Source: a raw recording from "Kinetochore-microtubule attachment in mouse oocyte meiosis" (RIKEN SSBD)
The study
The authors ask how the stability of kinetochore-microtubule attachments is controlled in space and time during meiosis I in mouse oocytes, looking at bivalent stretching, Aurora B/C kinase and the phosphatase PP2A-B56.

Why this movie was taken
It is one of many recordings made to follow PP2A-B56ε in live oocytes with or without monastrol, a kinesin-5 (Eg5) inhibitor that prevents normal bipolar spindle formation. The set mixes both conditions, and which one this oocyte had is not recorded, although the file name contains "monastrol". Left: confocal fluorescence, maximum projection of 25 planes 1 µm apart; green is 3mEGFP-PP2A-B56ε (by the folder name), magenta is not named and marks chromosomes or kinetochores. Right: transmitted light, middle plane only. Field 30 µm, 0.068 µm per pixel. 41 frames about 15.1 min apart, 0 to 602.5 min; 17 are missing and black. The stage at the first frame is not recorded. Depth is lost in the projection. Images are smoothed, gamma 0.8, with fixed contrast per channel, so a weak channel may show mostly background; bleaching is uncorrected. Whole-field jumps are probably re-centring.

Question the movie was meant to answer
Where is PP2A-B56ε relative to the magenta-marked structures, and does its signal there change over time?

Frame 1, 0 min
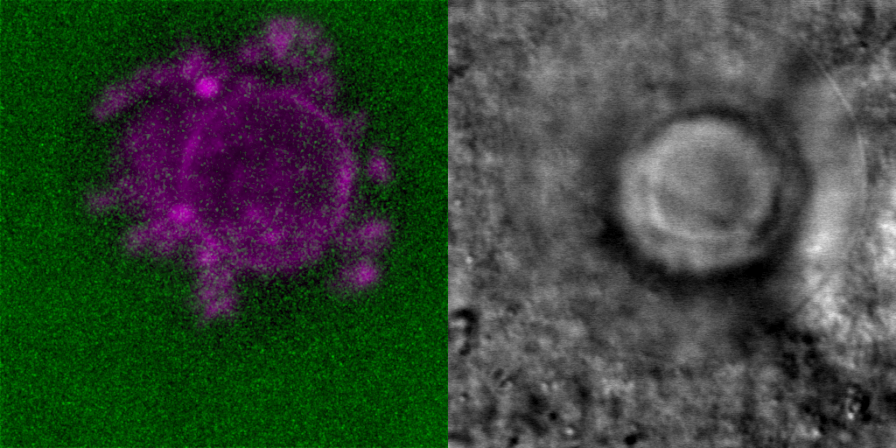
This is a mouse oocyte still held before meiosis I, with its nuclear envelope (germinal vesicle) closed and its chromatin gathered around the nucleolus. PP2A-B56ε is diffuse in the cytoplasm but almost absent from a rounded zone about 20 µm across that contains all the chromatin. Only an intact envelope would keep a large fusion protein out so sharply, and a thin arc in transmitted light follows the edge of that zone. The smooth, round body about 10 µm across is probably the nucleolus. The magenta marker, behaving like a chromatin label, forms a shell around it with brighter clumps and short arms outside, resembling the surrounded-nucleolus chromatin of fully grown oocytes. No separate, compact bivalents can be resolved.

Normally, the nucleolus and envelope disassemble, chromosomes condense into 20 bivalents, and a spindle without centrosomes forms around them. Kinetochore-microtubule attachments begin unstable: Aurora B/C phosphorylates kinetochore proteins and weakens binding, while PP2A-B56 opposes it. In mouse oocytes PP2A-B56 is recruited to outer kinetochores by BubR1 and to inner centromeres by Sgo2 [PMC12357305]; in human cells tagged B56ε goes mainly to the Sgo2 site [PMC6398977]. If monastrol is present, blocking Eg5 should leave a monopolar spindle and bivalents with little bipolar tension, testing how phosphatase recruitment relates to stretching.

PP2A-B56ε shows no kinetochore-like foci, as expected while the envelope separates it from the chromosomes.

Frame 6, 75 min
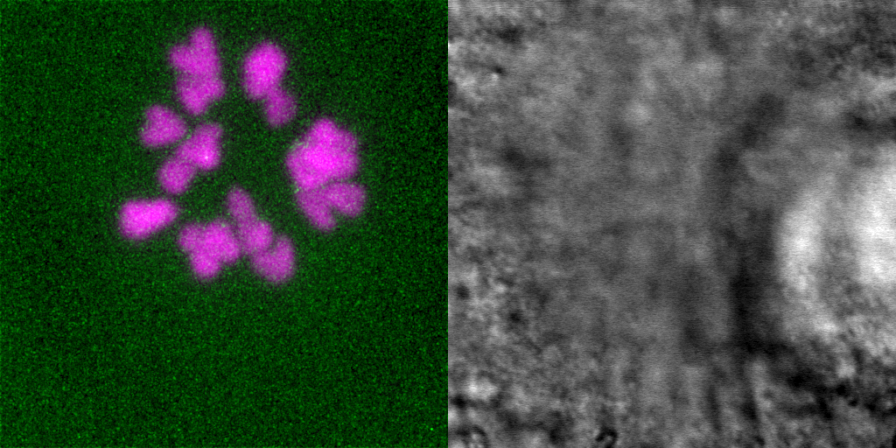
The oocyte has entered meiosis I. Its nuclear envelope broke down between 0 and 30 min: PP2A-B56ε, shut out of the nucleus at 0 min, has by 30 min spread evenly through that space, slightly stronger over the chromatin than around it, and the nucleolus is gone. The chromatin gathered into a compact mass with short arms by 30 min, then resolved by 75 min into thick, separate bivalents and overlapping clusters around a chromosome-poor centre. The large round body now beside the chromosomes is probably something else, perhaps an injection oil droplet.

Condensin-driven compaction after nuclear breakdown probably explains the denser chromatin. In other mouse oocyte work, microtubules then form an apolar ball and chromosomes move along its surface, later forming a belt [PMC12457643], which would fit this ring. A monopolar array under monastrol could look similar in projection, so the ring does not reveal the treatment.

Cytoplasmic PP2A-B56ε is dimmer than at 0 min. Dilution into the nuclear space is too small to explain this, so bleaching or protein loss is likelier. Tiny faint specks along some bivalent edges, notably facing the centre, may be its first recruitment to kinetochores or centromeres, but are barely above noise.

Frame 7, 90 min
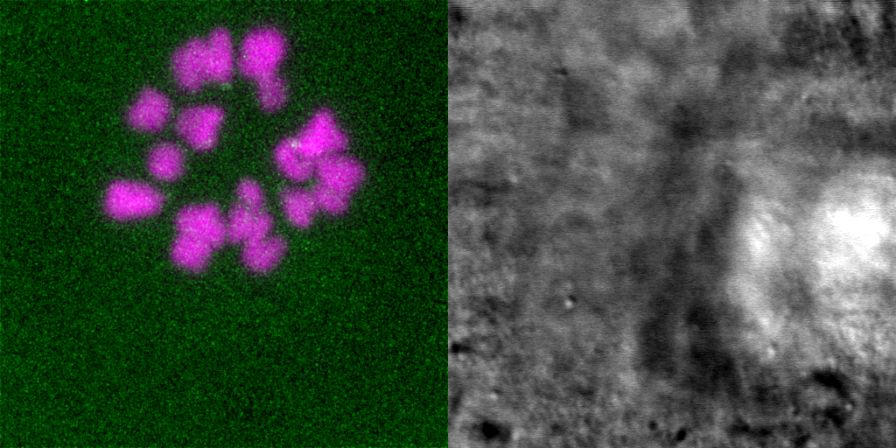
The bivalents keep condensing and separating but do not gather onto a plate. The crowded group nearest the large round body has loosened into several distinct lobes, and several neighbours are now shorter and rounder, although a bivalent seen end-on would also look round. The ring has kept nearly the same width and its chromosome-poor centre. Microtubules, unlabelled here, probably hold the chromosomes around that centre: faint streaks in transmitted light, absent at 30 min, now radiate from close to it. They would fit an early microtubule ball or a monopolar array.

PP2A-B56ε now has one focus clearly above noise, in the loosened group on its side toward the centre, with weaker specks in the cluster across the ring and at one inner chromosome edge. This strengthens the earlier suggestion of recruitment to kinetochores or centromeres, through BubR1 or Sgo2, where the phosphatase could oppose Aurora B/C or protect cohesin. Most bivalents still lack a clear focus, and no paired foci are resolved, so neither stretching nor attachment state can be judged. The weaker specks remain close to noise, so a general rise is not yet established.

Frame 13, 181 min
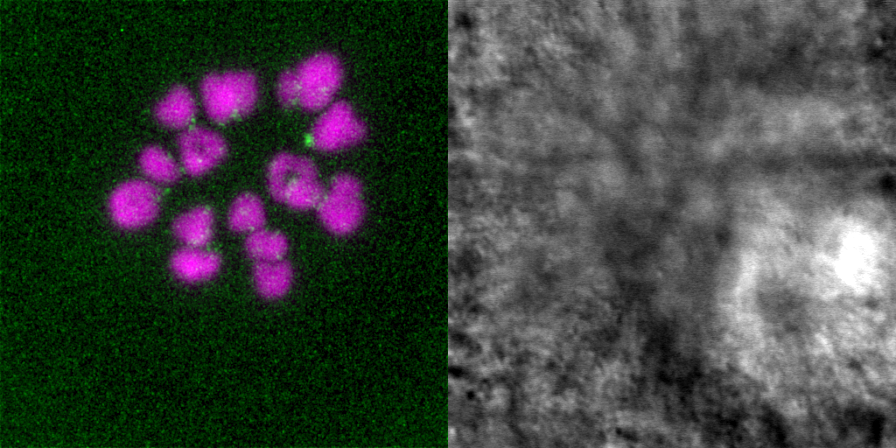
PP2A-B56ε is now accumulating at discrete sites on the bivalents, which are probably kinetochores. One focus at the inner tip of a triangular bivalent can be followed from 105 min and is brightest at 181 min. From 120 min, others appear on inner edges across the ring, and by 181 min many bivalents carry at least a faint one. These foci strengthen while the cytoplasmic signal dims, so bleaching cannot explain them; this supports the recruitment suspected earlier. Levels remain uneven, partly perhaps because foci overlying chromatin are harder to see.

The clearest foci face the chromosome-poor centre, and the triangular bivalent's tip points there, suggesting that microtubules pull kinetochores inward. More phosphatase there would be expected to counter Aurora B/C and stabilise attachments, though neither is measured here.

The bivalents have become smoother and better separated, and one shows a ring-like opening, perhaps reflecting two chiasmata. They still form no plate and show no clear opposed focus pairs, which fits a monopolar array under monastrol but also a slow prometaphase.

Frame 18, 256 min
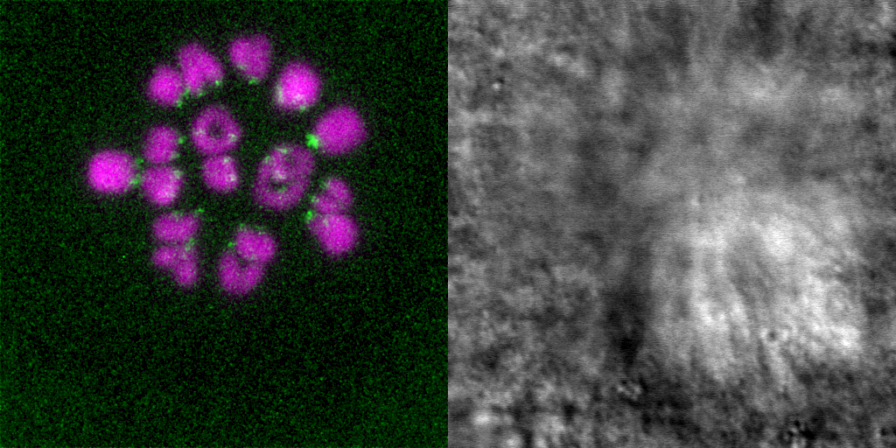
PP2A-B56ε continues to build up at probable kinetochores or centromeres, now on most bivalents. The rise is gradual: small foci at 211 min become more numerous and brighter by 241 and 256 min, while the cytoplasm keeps fading. The bivalent with the earliest strong focus still has the brightest, now broader and lobed, possibly several sister kinetochores close together.

The foci on bivalents around the edge lie mainly on their inward faces, and some, such as the outermost one, carry two close together. This suggests that both homologous kinetochores face the same centre, a layout expected around a monopolar spindle. At 241 min faint streaks in transmitted light radiate from that centre like an aster, which supports one microtubule focus. In a few inner bivalents seen as open rings, foci instead overlie the chromatin or line the opening, probably because they are viewed end-on.

Inward foci alone do not decide it: in another oocyte of this set they also face inward in early prometaphase, but its bivalents stretch about 3 h after nuclear breakdown. Here, about 4 h after it, there is no plate and no stretching, so a monastrol-induced monopole is more likely than slow prometaphase. If so, PP2A-B56ε accumulates without clear bipolar stretching, although attachments and tension remain unmeasured.

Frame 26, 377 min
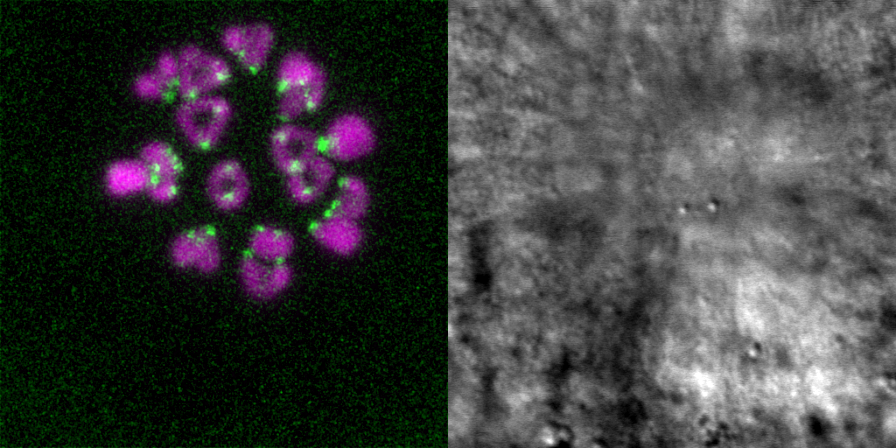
PP2A-B56ε keeps accumulating at probable kinetochores or centromeres: by 377 min nearly every bivalent carries distinct foci, brighter than at 256 min while the cytoplasm is dim. The rise is steady: the strongest foci gain roughly 40% by 316 min and a further 20% or so by 377 min, when the brightest reach the display ceiling. In this oocyte accumulation does not wait for chromosome alignment; either elapsed time or a lasting lack of bipolar tension could drive it.

Bivalents near the edge of the group often carry two foci on the same inward face, and one ring bivalent now tapers to a focus pointing inward. Both homologues' kinetochores therefore probably face one microtubule-rich centre. Early prometaphase can show such inward foci too, so the stronger evidence for a monopole is their persistence about 6 h after nuclear breakdown; a bipolar oocyte of this set had finished anaphase I by about 5.5 h. The apparent single large ring among the inner bivalents resolves into two by 301 min, and bivalents keep shifting and turning.

Open rings now show foci across from each other, probably homologous kinetochores. The small inner ring is slightly elongated along that axis, so modest stretching cannot be excluded. More phosphatase could favour stable attachments, but their stability is not measured here.

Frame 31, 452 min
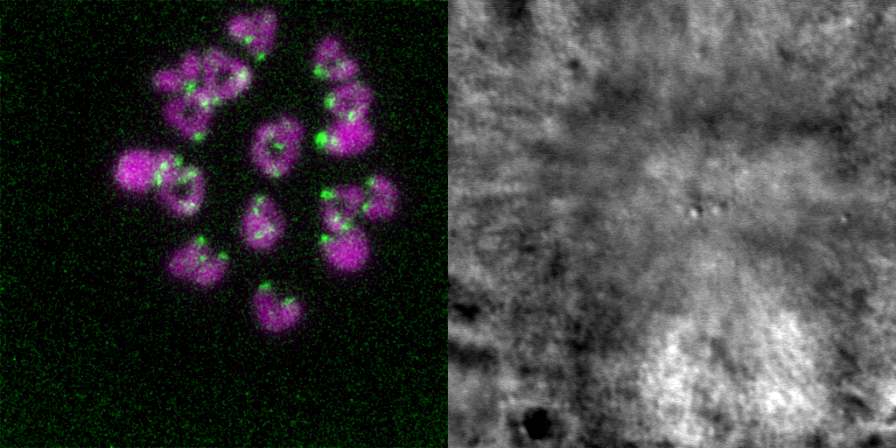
The bivalents keep changing places around a shared centre while PP2A-B56ε at their probable kinetochores holds at about the 377 min level. Most still carry distinct foci, whose average strength peaked near 392 min and is now slightly below the 377 min level, so net recruitment has probably reached a plateau. The brightest focus is at the display ceiling and cannot show a gain, and bleaching could hide a slow rise.

The clearest new evidence is bivalent geometry. The outermost bivalent separates from its overlapping neighbour by 392 min and appears as a U, with a focus on each inward tip and its closed side outward. Both homologues' kinetochores are probably pulled toward the same pole while chiasmata hold the arms together, strengthening the case for a monopole. The paired inner rings also part by 437 min: one appears to move to the centre, the other toward a neighbouring cluster. Microtubule attachments are therefore probably dynamic enough to allow movement, but this does not measure their stability.

The bivalents remain intact, with no sign of anaphase I. The central ring's focus inside its opening may be a kinetochore above or below it, flattened by projection.

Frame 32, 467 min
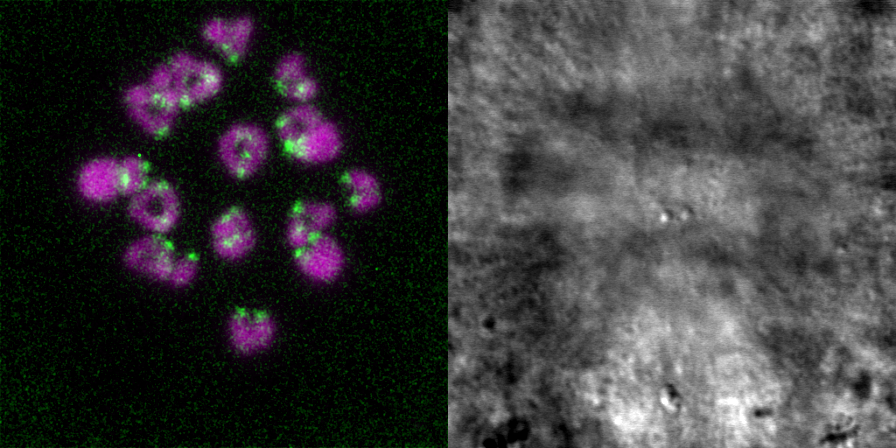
The bivalents keep shifting around a shared centre, and their PP2A-B56ε foci hold at about the same average level. This extends the plateau, although the brightest focus remains at the display ceiling and bleaching could still mask a slow rise.

As neighbours part, a second bivalent shows the geometry seen in the outermost one. The bivalent on the side of the ring opposite the dense pair has pulled clear of its cluster, revealing a curved body with two foci on its inward face and its closed side outward. Both homologues' kinetochores probably face the same pole, further favouring a monopole. The outermost bivalent sits about 1 µm farther from the central ring, with its paired foci still inward; turnover or sliding of microtubules, or ejection forces on the arms, could explain this, as could tilting in projection.

The central ring looks rounder, giving no sign of increasing stretch. All bivalents appear intact, so anaphase I has not begun.

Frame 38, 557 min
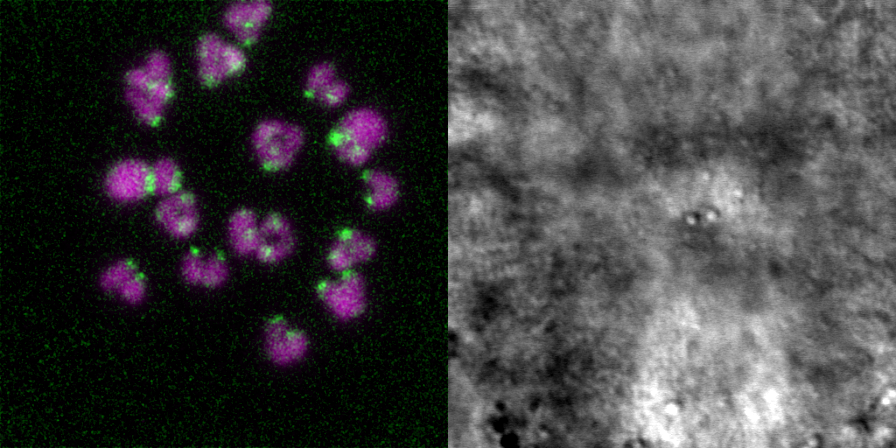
The oocyte remains in meiosis I with intact bivalents, which keep separating around a shared centre without forming a plate. Among neighbours that have parted, one is now an isolated U, with PP2A-B56ε foci on both inward tips, and the bivalent it overlapped shows two inward foci. In the dense pair across the ring, each member has its own stripe of foci on its inward side, one bivalent behind the other. Both homologues' kinetochores repeatedly facing one centre is best explained by a monopole.

The compact inner bivalent resolves into two by 497 min, and the one seen as an open ring by 557 min has foci across from each other. That view could reflect orientation and does not show stretching. The group spans at least 2 µm more along its longest axis, a minimum because one bivalent is cut by the edge of the field, through sliding, arm ejection or tilt.

PP2A-B56ε shows no net gain: the stronger foci average slightly less than at 467 min, consistent with a plateau under slow bleaching. In two bipolar oocytes of this set the foci weaken before anaphase I, so their retention fits an oocyte that has not moved toward anaphase. A checkpoint arrest would explain that, but late timing alone cannot prove one.

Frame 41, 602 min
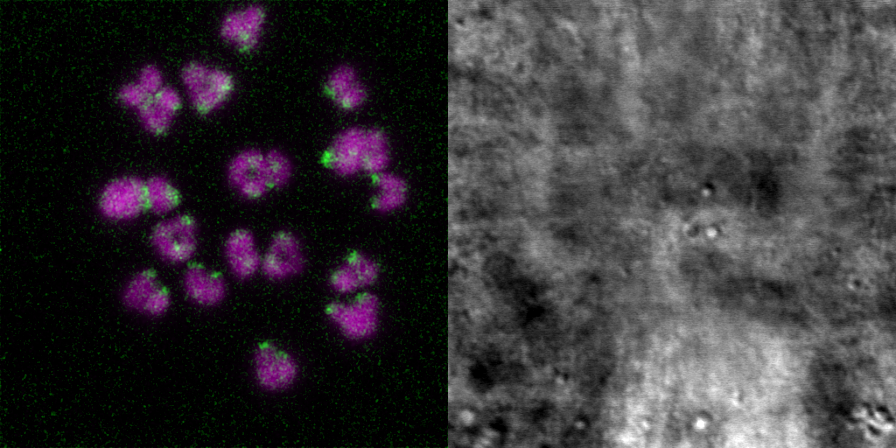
The oocyte ends the recording still in meiosis I: its bivalents keep shifting around a shared centre, with no plate and no separation of homologues. The adjoining inner pair has parted, leaving a clear gap, and the central bivalent now appears as a small ring with a lobe beside it, either a second bivalent emerging from overlap or the same one turned. The isolated U looks more compact, with its two foci still inward, probably because it has tilted. These movements fit continuing microtubule forces around a monopole.

PP2A-B56ε remains at probable kinetochores, mainly on inward faces. Its foci are about a fifth weaker on average than at 557 min, including the stripes in the dense pair. The cytoplasmic signal drops at the same time and the chromatin marker hardly does, so a general loss of the fluorescent protein's signal, by bleaching or otherwise, explains this better than release from kinetochores alone. Overall, PP2A-B56ε rose over hours without alignment, then levelled off. That supports recruitment that needs no clear bipolar stretching, whether driven by time or by lack of tension, although attachment stability and checkpoint activity remain unmeasured.

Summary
In meiosis I, Aurora B/C destabilises kinetochore-microtubule attachments, and PP2A-B56 at kinetochores is known to oppose it. At 0 min the oocyte's chromatin surrounds a probable nucleolus inside a closed nuclear envelope, and PP2A-B56ε is cytoplasmic and shut out of the nucleus. The envelope breaks down between 0 and 30 min, letting PP2A-B56ε reach the chromosomes. By 75–90 min the chromatin has condensed into bivalents arranged around a chromosome-poor centre. One PP2A-B56ε focus is then clear and the other specks are barely above noise. Foci appear on many bivalents by 181 min and on most by 256 min. They rise steadily to a maximum near 377–392 min, even as the diffuse signal fades. They then hold, with a slight decline, to 557 min, and are about a fifth weaker at 602 min, when the cytoplasmic signal falls too.

The bivalents keep shifting and separating but form no plate. Several become U-shaped, with paired foci facing the centre, so both homologues' kinetochores are probably drawn toward one pole while chiasmata hold the arms together. From 90 to about 390 min, faint streaks in transmitted light radiate from near that centre, as around an aster. No homologue separation is seen by 602 min, whereas two bipolar oocytes of the set stretch their bivalents and enter anaphase I by about 360–390 min of recording. This best fits an Eg5-inhibited monopole, although the spindle is unlabelled and the treatment unrecorded.

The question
PP2A-B56ε comes to lie in discrete foci on the chromatin-like marker, mostly at inward tips and faces of bivalents, where kinetochores probably are. In ring-shaped bivalents, foci also overlie the chromatin or line the opening. The signal there does change: excluded at 0 min, one clear focus at 90 min, widespread by 181 min, strongest near 377–392 min, roughly steady to 557 min, and weaker at 602 min.

The movie answers location clearly at bivalent scale, but only partly for kinetochores, which lack their own marker. Outer kinetochore (BubR1) and inner centromere (Sgo2) pools, both known in mouse oocytes [PMC12357305], cannot be told apart; in human cells tagged B56ε favours the Sgo2 site [PMC6398977]. The rise is clear because bleaching would lower the signal. Its exact kinetics, plateau and treatment dependence are not established by one uncorrected, projected recording in which the brightest foci reach the display ceiling. Other oocytes differ in timing: one bipolar oocyte had strong foci within 45 min of nuclear breakdown, and foci in both bipolar oocytes weakened before anaphase I.

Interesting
1. The bivalent array spreads from about 18 µm across at 90 min to about 26 µm along its longest axis at 602 min, mostly after 377 min. Growing microtubules or arm ejection forces could drive this. The spread is clear; its cause and true three-dimensional size are not. Tracking bivalents in the original stacks with labelled microtubules, with and without Kid inhibition, would test this.

2. PP2A-B56ε foci differ in brightness between bivalents, and one edge bivalent has a persistently strong cluster. Recruitment may vary with attachment, or sister foci may simply overlap. I am moderately sure of the difference, less so of its meaning. Volume measurements normalised to a kinetochore marker, with BubR1, Sgo2 and cold-stable microtubules imaged, would separate these.

3. Some bivalents enter the initially chromosome-poor centre, visible by 377 min, and sit there as rings. They could lie above or below the pole, or have moved through attachment turnover. I favour projection, with low confidence. Three-dimensional tracking with a pole marker would decide.

